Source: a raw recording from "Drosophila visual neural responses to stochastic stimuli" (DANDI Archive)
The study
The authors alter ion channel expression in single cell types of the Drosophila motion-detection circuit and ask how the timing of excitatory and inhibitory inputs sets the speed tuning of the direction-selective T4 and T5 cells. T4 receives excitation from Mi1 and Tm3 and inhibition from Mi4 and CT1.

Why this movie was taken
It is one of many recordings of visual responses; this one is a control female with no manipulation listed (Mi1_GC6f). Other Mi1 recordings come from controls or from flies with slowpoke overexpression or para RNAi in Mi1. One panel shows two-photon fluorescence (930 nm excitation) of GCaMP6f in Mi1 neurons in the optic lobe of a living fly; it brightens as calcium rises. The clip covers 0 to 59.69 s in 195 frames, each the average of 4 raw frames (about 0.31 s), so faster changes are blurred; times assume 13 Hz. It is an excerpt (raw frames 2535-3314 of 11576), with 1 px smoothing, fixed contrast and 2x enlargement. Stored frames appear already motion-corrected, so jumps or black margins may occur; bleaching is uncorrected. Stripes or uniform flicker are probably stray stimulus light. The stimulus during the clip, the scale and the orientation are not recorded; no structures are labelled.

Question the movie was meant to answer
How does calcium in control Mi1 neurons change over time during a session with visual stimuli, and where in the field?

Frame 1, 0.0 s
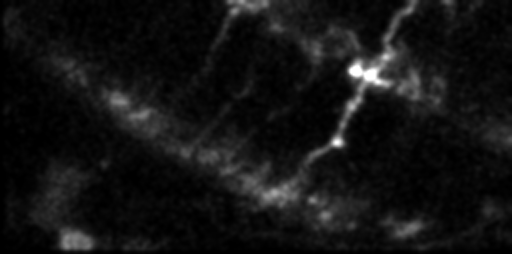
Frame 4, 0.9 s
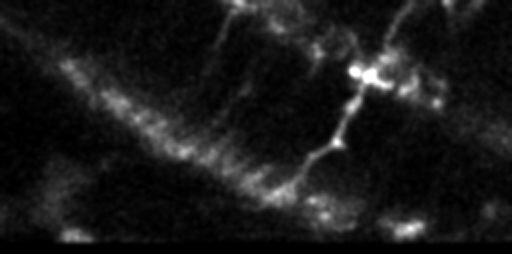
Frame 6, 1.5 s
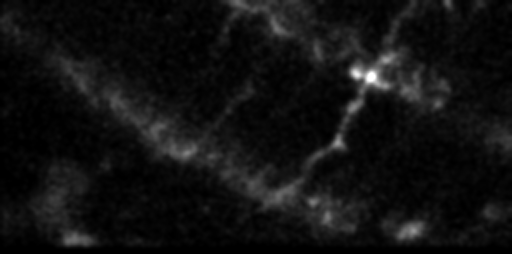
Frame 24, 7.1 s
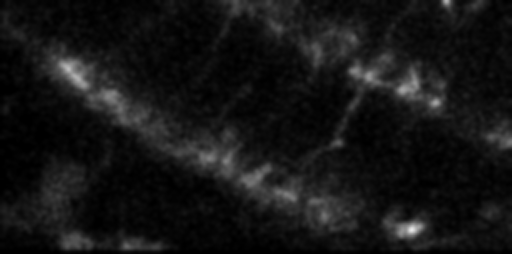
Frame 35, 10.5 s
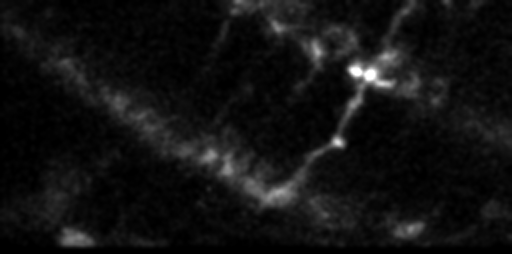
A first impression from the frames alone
The activity pattern may repeat about every 18.8 s (about 61 averaged frames), although the summary reports no regular rhythm. The frames and frame-by-frame notes show several distinctive events recurring at nearly the same lag. Shared lows fall near 6.5, 25.2 and 44.3 s, and again near 16.9, 35.4-35.7 and 54.5 s. Abrupt rises out of the low follow at 17.2, 36.0 and 54.8 s. Band peaks come near 10.2, 28.9 and 47.7 s. The first neurite is in its bright state near 0.9, 19.4-20.3, 38.8-39.1 and 57.5-57.8 s. The same oblique finger of near-band terminals stands out at 8.3, 27.1 and 45.8 s. Inference: a repeated (frozen) stimulus sequence or fixed trial period would produce this, and would turn the apparently irregular flicker into stimulus-locked responses with about three repeats. A slow cyclic movement of the brain is the main alternative. The events are dense, they were matched after the fact, and some do not fit: the low at 49.2 s and the peaks at 24.3 and 40.9 s lack clear partners.

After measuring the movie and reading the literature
Mi1 flicker is stimulus-locked, not an 18.8-second loop
In both pairs of recordings that overlap in session time (4 of 6 movies), the fast flicker of these fly visual neurons matches between different flies, pointing to one shared visual stimulus, while the claimed 18.8-second repeat is only a loose 19-21 s recurrence carried by a few structures.

Mi1 neurons carry brightness signals to the fly's motion detectors. The first reader proposed that their flicker in this control fly repeats every 18.8 s, as a looped stimulus would cause. The decisive test, the full session with its stimulus record, could not be run.

In this one minute a slow recurrence exists, but no exact loop was found. Self-similarity peaks broadly at 19-21 s, is not significant over all lags (p = 0.18), and vanishes when slow changes are removed. Of 12 traces, three are nominally significant and none after correction. The strongest, one neurite, prefers 65-68 frames rather than 61 and peaks unevenly. Averaging four raw frames blurs fast events but would not hide a loop at this scale: the same measure finds real matches between flies. Excerpting is a greater concern, since three cycles can recur by chance. The neurite lies in a single plane, so a focus change remains untested; in-plane motion does not recur comparably.

The stimulus-locking half of the idea fares better. Four of the six movies form two pairs overlapping in session time, and both match. A slowpoke fly and a control fly agree at the offset the frame numbers predict (r = 0.54, best of 231 lags), though their motion does not. This movie and a para-RNAi fly share only 14 frames, correlating 0.94 at exactly 181 frames; no other of about 1090 windows exceeds 0.73. All 46 and 53 bright tiles exceed 0.3. Added stray light is unlikely: changes grow with local brightness and survive subtraction of the dim regions, though more weakly in the first pair (0.37, second of 182). The other two movies have no overlapping partner, so the claim does not extend to them. The match is seen; that the visual stimulus causes it is inference.

The slow part is less settled. A ~10 s modulation appears in four of five other flies nominally, three after correction, and not significantly here (p = 0.08). Slow traces of the first pair match poorly at their true offset (0.26) and best about 10 s away (0.66), and this fly is nearly half a cycle out of phase with three others. I give a protocol cause 45%.

The nearest opened paper, PMC13211874, already drives Mi1 calcium with stochastic stimuli; the source paper was unreadable. What is left is modest: in these four movies, timing aligns across flies by frame number. The 18.8 s loop should be dropped.

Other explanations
1. Sequence looping every ~18.8 s. For: hump at 19-21 s and several matched events. Against: no narrow peak; fast r at most 0.19 at lags 60-62, against 0.54 and 0.94 for true matches between flies; slow peak nearer 64-66. 5%.
2. Movement or focus causes the slow recurrence. For: neurite correlates with x shift (-0.36) and right-field template similarity (0.59, though a brightening neurite itself raises that); raw shift power peaks near 59-61 frames. Against: contrast-normalised shift autocorrelation only 0.02-0.14 at 61-65; the neurite changes 3.7-fold after flank subtraction while the field to its left has no 20 s recurrence. No axial data, so focus is untested. 10%.
3. Chance or cell-specific slow bright states over three cycles. For: p = 0.18 over all lags, 0 of 12 traces after correction, uneven spacing, slow parts poorly matched across flies at the correct lag. Against: 65 is twice the ~10 s period of other flies. About 40% for the 20 s part.
4. Stray stimulus light. For: dim areas also match (0.57 and 0.74). Against: change proportional to brightness; bright-minus-dark still matches. 3% as main cause; a small share is possible.
5. Laser or instrument cycle. For: brightness-proportional change is also what laser power would give. Against: frame-exact match between separate recordings; mixed phase here (coherence 0.55); no ~10 s period in rec_15982819. 3%.

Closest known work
Nearest opened: PMC13211874 (passages): Mi1 GCaMP6f two-photon imaging during flashes and a 500 s ternary-noise sequence, used for receptive fields. Same: Mi1 calcium driven by stochastic stimuli. Differs: the passages read show no frame-by-frame matching across flies and no 10/20 s modulation.
PMC8371135 (opened, a check, passages): Tm9/T5 with ternary noise and a trial-reliability index. Same: noise-driven columnar cells, repeated trials. Differs: cell types; no such period in the passages read.
PMC2628724 (not opened; search opening): early fly vision with repeated naturalistic contrast. Differs: photoreceptors and lamina cells.
PMC9474608 (source): tried, not readable.
Left as new: only the alignment of these particular recordings and the unexplained slow part.

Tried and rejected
Exact 61-frame loop by pixels, components, regions and whole field: not found. Duplicate frames: none; saturation about 0.02%. In-plane motion: insufficient.
Cross-fly scan over any lag, 30 tests (15 pairs, slow and fast): 9 had p < 0.1 by a 60-surrogate null; only other6/other4 fast was at its expected lag. Unexpected ones include rec_15982251/rec_15982376 all-band p = 0.0 at -38 and the matched pair's own all-band peak at -59 instead of -91 (p 0.017). Two series sharing a ~10 s rhythm will do this, so the null is too weak for slow traces.
~10 s period, AR(1) p: rec_15982251 0.0127 (fails correction), rec_15982279 0.0007, rec_15982698 <0.001, rec_15982376 0.0013, rec_15982819 0.67, this movie 0.08.
Common 10 s phase: not established. Peak times modulo 10 s are about 0.4, 0.5 and 1.3 s in rec_15982279, rec_15982698 and rec_15982376, but 5.3 s here, and 8.1 s in rec_15982251, whose session has a different length (10 minus the values printed in a check, which have the opposite sign).
The first motion script failed and was rerun.

